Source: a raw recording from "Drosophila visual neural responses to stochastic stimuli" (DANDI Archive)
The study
The authors image motion-detection neurons in the optic lobe of living fruit flies viewing visual stimuli. They alter ion channel expression in single cell types to ask how the timing of excitatory and inhibitory inputs affects the speed tuning of motion detection.

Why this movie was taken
It is one of many recordings collected to measure the response dynamics of individual cell types. This is a control female with no manipulation listed; other recordings have NaChBac or slowpoke expressed in Mi1. Axons of Mi1, an excitatory medulla input to T4 cells, carry GCaMP6f (brighter when calcium rises). One grey panel, two-photon fluorescence, 930 nm excitation. The clip lasts 59.69 s from within a longer recording: 195 frames, each averaging 4 raw frames, about 0.31 s apart at the stated 13 Hz (a conflicting header says 3 Hz, taken as an error). Averaging blurs faster changes. Scale is not recorded. Stimuli were used in the session, but what was shown during this clip, and when, is not stored. Stored frames appear motion-corrected; 559 of 780 raw frames were shifted back, so black margins and jumps are processing effects. Horizontal stripes or uniform flicker are probably stray stimulus light. Contrast is fixed, with 1 px smoothing; the view may be rotated or mirrored. The clip was not chosen for its content and may be uneventful.

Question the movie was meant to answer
Does calcium in unmanipulated Mi1 axons change over time during a visual stimulus session, and if so, where and how fast?

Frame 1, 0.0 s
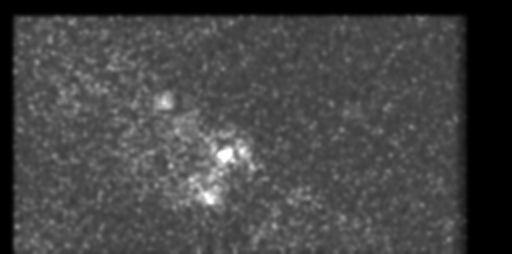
Mi1 neurons repeat across the medulla, one per visual column, so each reports on roughly one point in space. From other work, brightening makes photoreceptors hyperpolarise L1, which cuts L1's release of inhibitory glutamate onto Mi1 and lets Mi1 depolarise. That route is not the whole story: ON responses are spread over several synapses, GABAergic ones included, and survive loss of the glutamate receptor from single ON cell types (PMC6845231). Mi1's axon terminal in the deep medulla then admits calcium and releases acetylcholine onto the shafts of T4 dendrites, while inhibitory inputs sit at their bases (PMC5435463). The timing of Mi1's response should therefore help set T4's speed tuning, and this unmanipulated female gives the baseline against which animals with altered Mi1 channels can be compared.

At this moment, GCaMP6f signal is concentrated in a few compact spots, probably Mi1 terminals: two strong ones close together, one with a weaker neighbour, and a dimmer one set apart along the same band. Fainter signal surrounds them, and most of the field is near the noise level. The terminals' calcium may differ because their columns see different light, but one frame cannot separate that from unequal indicator expression or depth in focus. Only changes over time can show activity. Because Mi1 signals within a few hundred milliseconds, frames 0.31 s apart will blunt its fastest transients.

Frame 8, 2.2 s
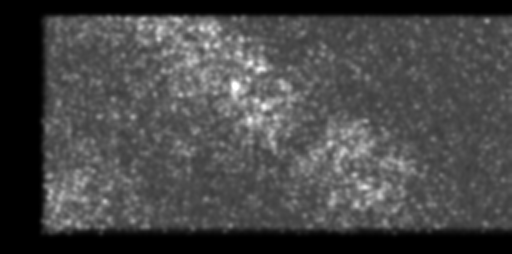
Mi1 signal first falls in the opening terminals and then rises across several groups together, by calcium, by a change of depth, or by both. The strong terminals are still bright at 0.3 s but near background by 0.6 s. That is fast enough for a GCaMP6f decay after Mi1 repolarises; in another control fly whose tissue stays still, Mi1 terminals can change about twofold between such frames. A slight change in depth would also dim both together. One terminal is brighter again at 1.2 s and weak by 1.5 s, too brief to count as a response.

By 2.2 s GCaMP signal fills a broad, grainy band and two separate patches. The large sideways jump that comes with this is mostly made by the alignment processing, because the picture's border jumps by nearly the same distance, so it is poor evidence that the brain moved. Synchronous excitation of many columns by a brightening stimulus therefore stays a serious possibility. The grainy look would also suit a slice through Mi1 arbors at another depth. My earlier statement needs tightening: change over time indicates activity only when the same terminals stay in focus.

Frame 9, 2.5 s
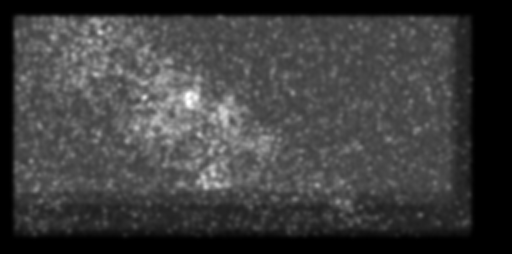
Mi1 arbors stay bright as a band while the view shifts again, probably in large part because of the alignment, so little here can be read as new calcium. The grainy band of GCaMP signal persists but sits displaced, and what had been near-background tissue beside it now contains band signal. That gain comes from neuropil moving into place, not from Mi1 axons newly admitting calcium. The compact bright spot within the band is probably the same terminal, still bright and shifted along with it.

The two separate patches have mostly faded, while a small cluster near the band stands out. Local repolarisation of Mi1 in some columns could lower calcium this unevenly, and so could loss of focus or smearing: the dim lower margin shows that this average mixes alignment positions. The synchronous excitation I allowed at 2.2 s gains no support, since the patches did not stay bright with the band.

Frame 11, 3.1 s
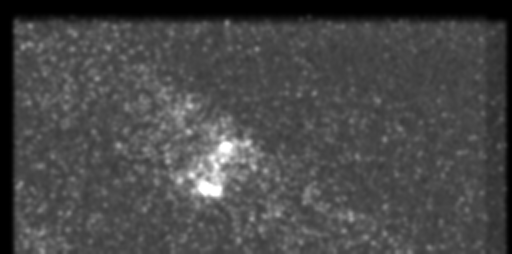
Two Mi1 terminals probably come back into the focal plane, though this is also the best candidate so far for a calcium rise. The small cluster beside the band keeps nearly the same place through this interval. It brightens modestly by 2.8 s, then sharply by 3.1 s into a compact, saturated terminal. A second site close by goes from faint to intense in that last step, with weaker signal between them that may be fine Mi1 arbor.

GCaMP6f can rise this fast when a depolarised terminal admits calcium. However, the grainy band dims as these sites brighten, and the pair resembles the two strong terminals at 0.0 s, so return toward the opening depth is likelier. Brightening confined to a few columns could also single them out, but the stimulus is unknown.

The spot I followed to 2.5 s is lost by 2.8 s, so its identity as one persistent terminal is less secure. A decay while this pair stays sharp would favour calcium.

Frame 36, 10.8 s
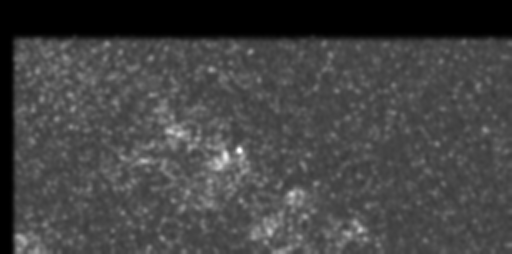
Mi1 terminals give two promising calcium candidates here, a fast decay and a slow swell. The pair bright at 3.1 s falls without leaving its place: its signal is nearly halved by 3.4 s, when the two terminals are still plainly outlined, and is close to its floor by about 4.0 s. This partly meets my test of decay in terminals that stay sharp, and the pace is plausible for GCaMP6f after Mi1 repolarises. Depth could still have changed, because the pair becomes hard to recognise as it reaches the haze.

From 5.2 to 7.1 s the band's upper part then brightens step by step to nearly three times its level, and falls back by about 8.3 s, while the tissue holds its place from 5.5 to 8.0 s. A separate patch at the tissue's edge strengthens as this part falls, peaking near 8.3 s, and fades afterwards. Columns excited in turn would do this, but a slow tilt or drift in depth would trade the two in the same way.

By 10.8 s several patches beyond the band are clearer. Fainter signal was seen nearby earlier, so these are probably recurring Mi1 arbors rather than newly recruited columns.

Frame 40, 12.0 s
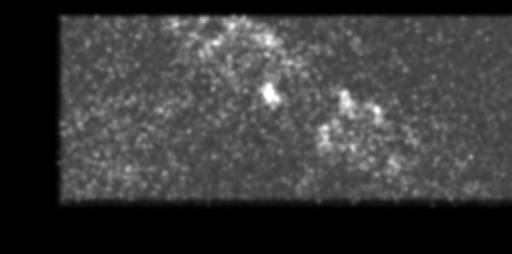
One small group of Mi1 terminals within the band may admit calcium between 10.8 and 11.4 s, a good candidate because the tissue barely moves. Two small spots give way to a brighter focus at 11.1 s and a larger, partly saturated pair by 11.4 s, while a neighbouring patch keeps its place and changes less. This is a recovery rather than a first response, since the same terminal was already bright at 10.5 s and only dipped at 10.8 s. A dip and rise confined to one or two columns would suit brief changes in L1's inhibition of Mi1. However, the surrounding haze thins and a more distant patch fades at the same time, so a small change in depth could also have sharpened the pair.

At 11.7 s the average mixes more than one alignment position, which by itself smears the terminals. By 12.0 s a compact bright terminal and a separate cluster stand out, and the cluster carries clearly more signal than before. The view has jumped, but the picture's border jumped by the same amount, so the brain need not have moved. Shared excitation of several columns, or a new depth, could each have brightened them.

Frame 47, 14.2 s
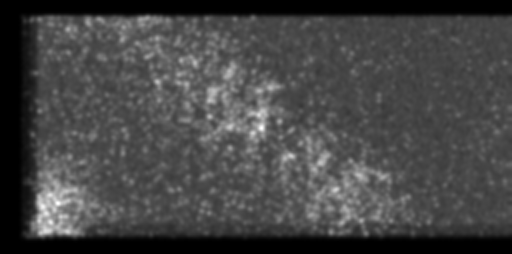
Mi1 terminals along the band and in the neighbouring cluster brighten, weaken and brighten again together, either because many columns are excited together or because the plane of focus rocks through the arbors. Both groups are strong at 12.3 s, weak by 12.9 s, strong again at 13.5 to 13.8 s in an arrangement close to that at 12.3 s, and falling by 14.2 s. Signal away from the arbors stays flat, so stray stimulus light does not explain the gain.

The view shifts in the same direction at both dips, but that shift is largely the alignment's and is weak evidence for movement. Better evidence for depth is that the terminals turn diffuse at 12.9 s. Followed as the same piece of tissue, the edge patch gains nothing clear at 12.9 s and only about a fifth from 13.8 to 14.2 s. It may be Mi1 arbor in another layer.

The best calcium candidate is 13.5 to 13.8 s, when three terminals stay nearly fixed and similarly bright while the neighbouring cluster gains about a third. Local columnar excitation would fit, but a slight tilt could too, and the next shift removes any chance to follow a decay.

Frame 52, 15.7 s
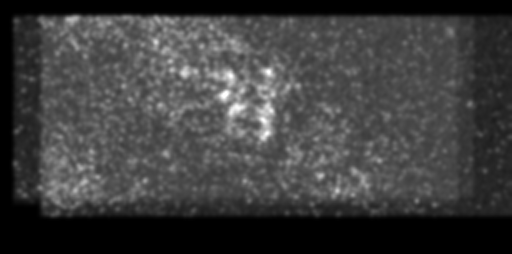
Mi1 arbors lose and regain signal together, which either a shared calcium fall and rise across columns or a passage out of focus could produce. Between 14.2 and 14.8 s the band and the edge patch fade together to little above background. Both recover by 15.1 s, and by 15.4 s three compact terminals are intense, two of them saturated, beside a clearer neighbouring cluster. Widespread L1 inhibition followed by its release could dim and then excite many Mi1 columns within a second. The view also jumps at nearly every step, but the picture's border jumps with it, and the 14.5 s average is smeared by mixing, so neither shows that the brain moved.

By 15.7 s the saturated terminals are replaced by several smaller spots in a different arrangement and the neighbouring cluster weakens, so this may be another slice rather than GCaMP decay in the same terminals. The shared fading shows that a simple trade of brightness between band and edge patch does not describe the arbors: here they rise and fall together.

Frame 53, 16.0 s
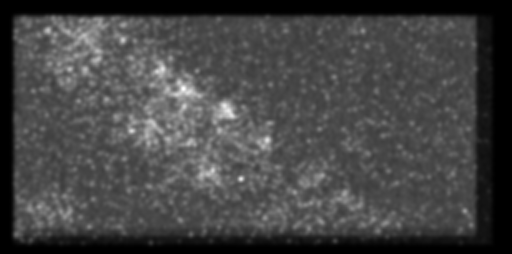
The Mi1 arbors probably move again through the focal plane, so this interval gives no clean calcium decay. Within 0.3 s the compact, intense spots at 15.7 s give way to a broad, grainy band with four softer patches spaced along one edge, while the tissue shifts. Mi1 repolarisation could dim a terminal this quickly, but it would not also spread signal through neighbouring neuropil and rearrange the bright sites. Widespread columnar excitation could brighten the band, though a slice through more of the diffuse arbor is likelier.

The patches' roughly regular spacing suggests terminals in neighbouring columns cut along one medulla layer, but their identity is a guess. Weaker arbor signal farther from the band persists with less change, arguing against a uniform loss of calcium.

My reading at 15.7 s needs a caveat: the stepped margins show that average mixed brain positions, so some of its small spots may be the same terminals recorded twice.

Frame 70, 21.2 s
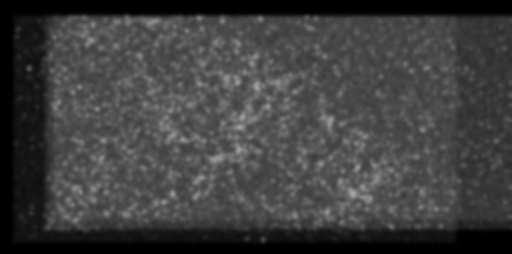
Neighbouring groups of Mi1 terminals change in opposite directions here, among the strongest candidates so far for separate columnar calcium changes. One group in the band is saturated at 16.9 s and falls step by step to about a third of that signal by 17.8 s, keeping its place, with one terminal still bright inside it. A neighbouring three-part cluster rises over the same frames, peaks at 17.8 s, and is clearly weaker 0.3 s later with its shape largely preserved. The first group is saturated again by 19.1 s and once more at 20.0 s, while the cluster gains little.

Light changing at different times in adjacent columns would let each Mi1 depolarise separately and produce this. The opposite movement is unusual, since the two groups have so far tended to brighten together at 12 to 15 s, and the cluster's strong peak lasts only one frame. Tilt of the brain could also trade focus between the groups, so depth is not excluded.

At 21.2 s all compact terminals give way to faint, diffuse signal. The average there combines widely separated alignment positions, so smearing explains much of this loss and it cannot be read as shared repolarisation.

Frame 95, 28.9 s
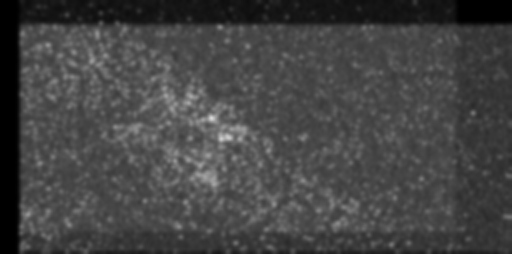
Two neighbouring groups of Mi1 terminals brighten together again, then fade into smaller, local flickers. Both groups are sharply outlined from 21.5 s and stay strong to 23.1 s, with the neighbouring cluster peaking at 22.8 s at more than three times its level at 20.9 s. Signal away from the arbors does not rise. Similar joint gains came at 2.2 s and from 12.0 s, so the three began about 10 s apart. Another control fly, whose tissue hardly moves, also shows Mi1 signal cycling about every 10 s, so a repeating stimulus exciting many columns is a good explanation. The view jumps at the same moments, mostly through the alignment, and a recurring change of depth is still possible.

At 23.4 s both groups weaken, and by 23.7 s, in a mixed average, only a grainy band is left. At 25.5 s both groups are briefly intense, and at 26.2 s one near-side terminal saturates. That terminal is lost at 26.8 s, when the edge patch is bright, partly returns at 27.7 s, and is a soft patch by 28.9 s. Such brief changes could be calcium in single columns or shifts of focus; the view is too unsteady to choose.

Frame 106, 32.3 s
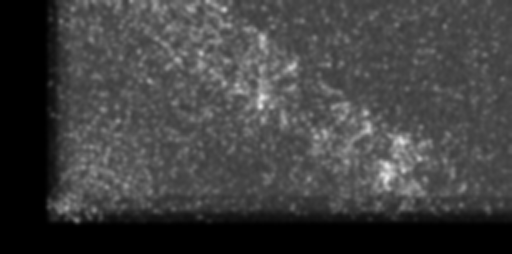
A small group of Mi1 terminals probably admits calcium and then begins to clear it, in one of the clearer rise-and-fall sequences so far. One terminal is weak at 29.8 to 30.5 s, saturates by 30.8 s, and at 31.1 s is larger, with a bright neighbour and stronger signal in nearby terminals. The group's signal more than doubles in this 0.6 s. By 31.7 s it has fallen by about a quarter without losing its place, and its outline is still recognisable. Release from inhibition in a few columns, then partial repolarisation, would fit. The tissue holds its place through the sequence, both before and after alignment, apart from the mixed average at 30.8 s. Saturation hides the true peak, so the rise is not a measure of Mi1's speed.

Depth remains a real rival. Faint, blurred tissue at 29.5 s precedes the rise, the haze thins as the terminals sharpen, and the diffuse arbor along the band strengthens as they dim. A more distant patch also brightens as nearer ones fade.

By 32.3 s spread-out arbors fill a displaced view, ending any further tracking of the decay; much of that displacement comes from the alignment.

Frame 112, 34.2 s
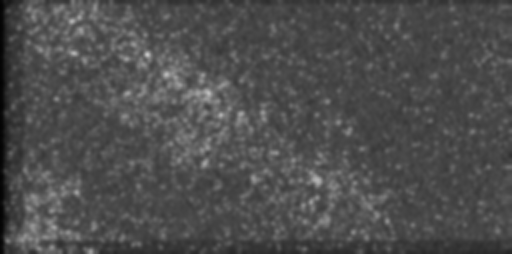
Both groups of Mi1 terminals brighten and fade together over about 2 s, as a shared calcium response would, although depth may also change. By 32.9 s the spread-out arbors give way to two groups of compact terminals, those in the band saturated. The neighbouring cluster climbs from near its floor at 31.7 s to more than five times that signal at 33.5 s, then both groups fall through 33.8 s to diffuse signal at 34.2 s. This joint gain begins about 10 s after the one at 21.5 s, as that one did after 12.0 s, and signal away from the arbors again stays flat. A stimulus that repeats and excites many columns would fit.

At 33.2 s the band's terminals alone dip by about a quarter, while the cluster keeps its signal. Columns seeing different light could do this, but that average mixes alignment positions.

The view jumps out and back with the picture's border, so the jump itself is mostly processing. The blur at 33.8 to 34.2 s, with the edge patch strengthening, still allows some loss of focus; more edge tissue also lies in the scanned field then.

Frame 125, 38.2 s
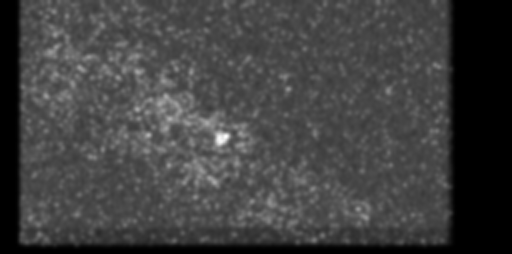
One Mi1 terminal flickers on and off several times, on a timescale that suits brief calcium transients in a single column, though small changes of focus could do the same. After the loss at 34.2 s, four soft patches emerge in the band by 34.8 s, recalling the slice at 16.0 s, and dim by 35.4 s in an average that mixes positions.

From 36.0 s the terminal is a small spot, is lost at 36.6 s, bright at 36.9 s, lost again at 37.2 s and bright from 37.5 to 38.2 s. It is not a steady rise. The tissue keeps the same place from 36.0 to 37.2 s, so sideways movement does not cause the first on-off cycles. A neighbouring group sharpens with it at 36.9 s and has softened into diffuse arbor by 38.2 s. From 37.2 s the haze is also stronger than at 36.9 s, so focus or shared arbor signal may be changing too. Columns seeing briefly different light would fit changes this fast and this local, whereas a slow, sustained depolarisation gains no support.

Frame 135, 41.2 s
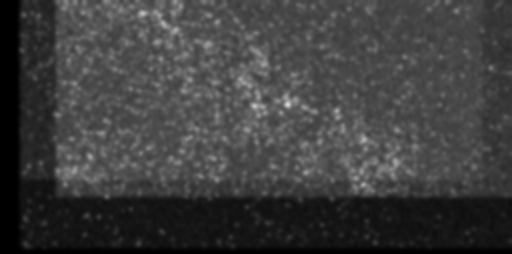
The flickering Mi1 terminal dims, briefly returns and is lost, as repeated small calcium transients or changing focus would make it. It is softer at 38.5 to 38.8 s, bright again at 39.1 s, still visible at 39.4 s, and by 39.7 s only diffuse arbor remains at its site. Meanwhile the edge patch strengthens from 38.8 to 40.0 s and weakens by 40.6 s. The band recovers at 40.3 s before the patch has gone, so the two only loosely trade brightness. A slow tilt could lie behind that, or arbors in two layers excited at different times.

The best calcium candidate is the step from 40.3 to 40.6 s, when the tissue hardly shifts. The band's upper part loses more than a third of its signal while a small spot brightens close to the lost terminal's place. Adjacent columns seeing different light could do this, though tilt could match it.

By 41.2 s alignment positions are mixed in the average, leaving a displaced, grainy band, which ends tracking.

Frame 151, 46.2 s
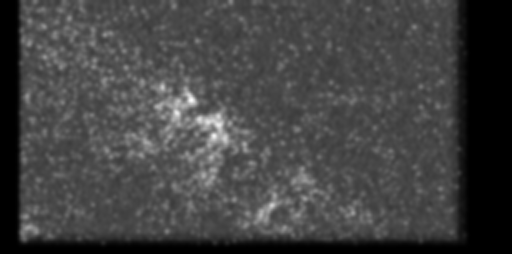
Both groups of Mi1 terminals gain signal together from 41.5 to 42.5 s, with the neighbouring cluster about four times as bright as at 40.6 s. Earlier joint gains began at 2.2, 12.0, 21.5 and about 32.3 s, so this continues a spacing of roughly 10 s, and shared excitation by a repeating stimulus would explain it. At 42.2 s one terminal is compact and saturated, beside another with a bright, narrow extension, probably a stretch of Mi1 axon or branch lying in the plane. All have faded by 42.8 s. The view jumps with the picture's border, so it does not show that the brain moved, but the plane may still have changed.

Two smaller joint gains follow. The band and cluster strengthen at 44.0 to 44.3 s and fade by 44.9 s; by 46.2 s both are brighter again, most strongly in the band, and the arbors' outlines sharpen. Excitation of both sets of columns would fit, and so would returning focus, because dim terminals near the noise look blurred in either case. Averages that mix positions weaken the comparison. The small spot bright at 43.7 s is lost by 44.6 s and cannot be judged.

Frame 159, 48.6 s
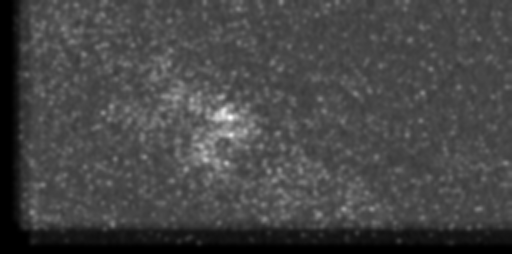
Mi1 terminals in the band stay active as a group while the brightest site moves among them, which could be separate columnar calcium changes, though tilt or depth remains a rival. At 46.5 s the arbors look beaded, and by 47.1 s two sites along the band's far side are intense. By 47.4 s both have softened, while a terminal on the near side brightens at nearly the same place and stays bright at 47.7 s. Columns seeing different light could do this. GCaMP6f could fall substantially in 0.3 s, but the 47.1 s average mixes alignment positions.

At 48.0 s one of the faded sites returns, and at 48.3 s it is saturated, with signal linking it to the near-side terminal, perhaps fine arbor in the plane, while the rest of the band thins. Over these two seconds the band's terminals as a whole gain more than half again. The neighbouring group holds its level and is strongest at 47.7 to 48.0 s, so the joint brightening at 46.2 s is sustained. By 48.6 s both groups have fallen sharply together. Shared repolarisation or a loss of focus would each fit that, and the site's softening does not decide between them.

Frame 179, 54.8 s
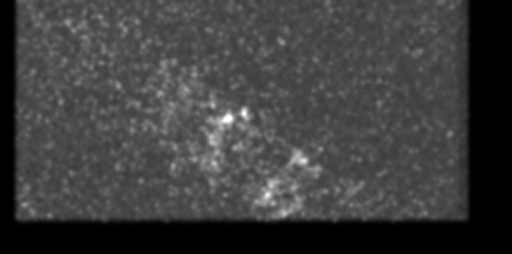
Two groups of Mi1 terminals rise and fall together around 50.2 s, the best candidate in this interval for a shared calcium response. From 49.2 s both strengthen, peak at 50.2 s with the neighbouring group about three times its starting signal, and are back near their floor by 51.4 s. This time there is no large jump of the view: the tissue and the picture's border stay within a few per cent of the field from 49.8 to 51.4 s. The gain follows the one at 41.5 s by about 9 s, close to the earlier spacing, so excitation by a repeating stimulus fits. A change in depth without sideways movement could look the same.

The band's far-side site is saturated again at 50.8 s and soft by 51.4 s. The band alone then strengthens to 52.3 s and falls to its dimmest by 52.9 s, while the neighbouring group stays low. Columns seeing different light could separate the groups this way, but tilt could too.

At 54.8 s two compact, intense spots appear in the band and the neighbouring group brightens with them. Their outlines sharpen and the more distant patch weakens, so refocusing remains possible.

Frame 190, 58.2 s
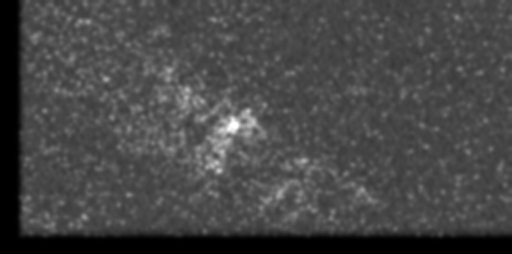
One Mi1 terminal in the band brightens repeatedly while the neighbouring group fades, which could be separate columnar calcium changes. The terminal is saturated at 55.4 s, soft at 56.0 s, intense from 56.3 to 56.9 s, weak at 57.2 to 57.5 s, saturated at 57.8 s and still bright at 58.2 s. The terminal and its neighbours gain about half from 56.0 to 56.3 s and double from 57.5 to 57.8 s, each within one 0.3 s step in which the tissue hardly moves sideways. Repeated release of Mi1 from inhibition could do this. In another control fly with still tissue, Mi1 terminals change as much between frames. The arbors look blurred at both dips and the 57.5 s average partly mixes positions, so changing focus is not excluded. So few cycles cannot establish a rhythm.

The neighbouring group's fall by 55.4 s is another calcium candidate. At 56.9 s the brain returns to nearly the same lateral position as at 54.8 s and the band's paired spots reappear, yet this group stays weak. Lateral position alone therefore does not explain its loss. Lower calcium in those columns would, but so would a different depth or tilt, as the stronger, more distant patch suggests.

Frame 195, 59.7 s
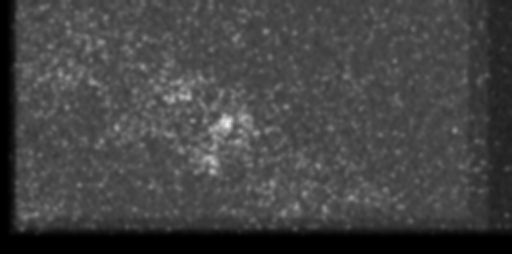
The Mi1 terminals in the band probably slip out of focus and return once more. By 58.5 s the bright terminal and the strand linking it to a second site give way to broad, grainy arbor; a compact spot returns at 58.8 s, and by 59.1 s only diffuse signal remains as the tissue shifts. By 59.7 s the terminal and second site are compact again in nearly their earlier arrangement, while the neighbouring group stays weak. Mi1 repolarising and depolarising could dim and restore a terminal this fast, but would not blur and resharpen the arbors.

The neighbouring group's outlines are partly visible at 58.2 and 58.8 s, so its earlier fading was probably not a lasting calcium fall, as I had favoured.

Over the clip, Mi1 signal clearly changes within 0.3 s and differently among terminals. Columnar calcium responses are plausible, but without a depth reference or stimulus timing, neither their place nor their speed can be established here.

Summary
From other work, brightening hyperpolarises L1 and reduces its glutamatergic inhibition of Mi1, one of several synapses that shape ON responses (PMC6845231). Mi1 then depolarises, its terminals admit calcium, and it excites T4. Each Mi1 serves one column, so neighbouring terminals can respond together or separately.

Here, terminals in the band and in a neighbouring group repeatedly gained and lost GCaMP6f signal, usually together. Clear joint gains came at 2.2, 12.0–14.2, 15.4, 21.5–23.1, 32.3–33.8, 41.5–42.5 and 50.2 s, with brief ones such as 25.5 s between. Signal away from the arbors stayed flat, so stray light does not explain them. The sideways jumps at most of these times are largely alignment processing, because the picture's border jumps too, and do not show that the brain moved. Changes of depth probably did occur, since compact terminals sometimes gave way to grainy arbor (2.2, 14.2, 34.2, 58.5 s). Local changes in terminals that held their place were a rapid fall at 3.1–4.3 s, a swell and fall at 5.2–8.3 s, opposite changes in neighbouring groups at 16.9–17.8 s, a rise at 30.5–31.1 s, and on-off flicker at 36.0–38.2 and 55.4–58.2 s.

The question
Signal in unmanipulated Mi1 axons changes over time, within 0.3 s at the fastest and in a loose cycle of about 10 s, mainly in compact terminals of the band and the neighbouring group. Calcium is a likely contributor. In another control fly whose tissue hardly moves, Mi1 terminals change about twofold between frames, mostly together, and some repeat about every 10 s. The cycle is weak here: phase within 10 s explains about a fifth of the neighbouring group's changes, and little in the main terminals. Depth is not excluded for any single event. The 50.2 s event, with little sideways movement, and the fall after 3.1 s are the best single cases. No Mi1 rise or decay time can be given, because averaging, saturation and missing stimulus times hide it. A calcium-independent second marker would be needed.

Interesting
1. Joint gains began about 9 to 11 s apart (2.2, 12.0, 21.5, 32.3, 41.5, then a 50.2 s peak). A repeating stimulus may excite many columns, and the changed pattern may then mislead the alignment. Moderate confidence. Record stimulus times, co-express tdTomato and repeat in darkness; a GCaMP/tdTomato ratio that follows the stimulus would support this.

2. Neighbouring groups moved oppositely at 16.9–17.8 s, although over the whole clip they tend to rise together. Their columns may have seen light change at different times. Low to moderate confidence. Map each column's receptive field with a second marker present.

3. The edge patch peaked at 8.3 s, about 1.2 s after the band's upper part, but at 12–15 s it rose and fell with the terminals. It may be Mi1 arbor in another medulla layer, responding with its own delay or brought in by slow tilt. Low confidence. Volume imaging with a layer marker would separate these.

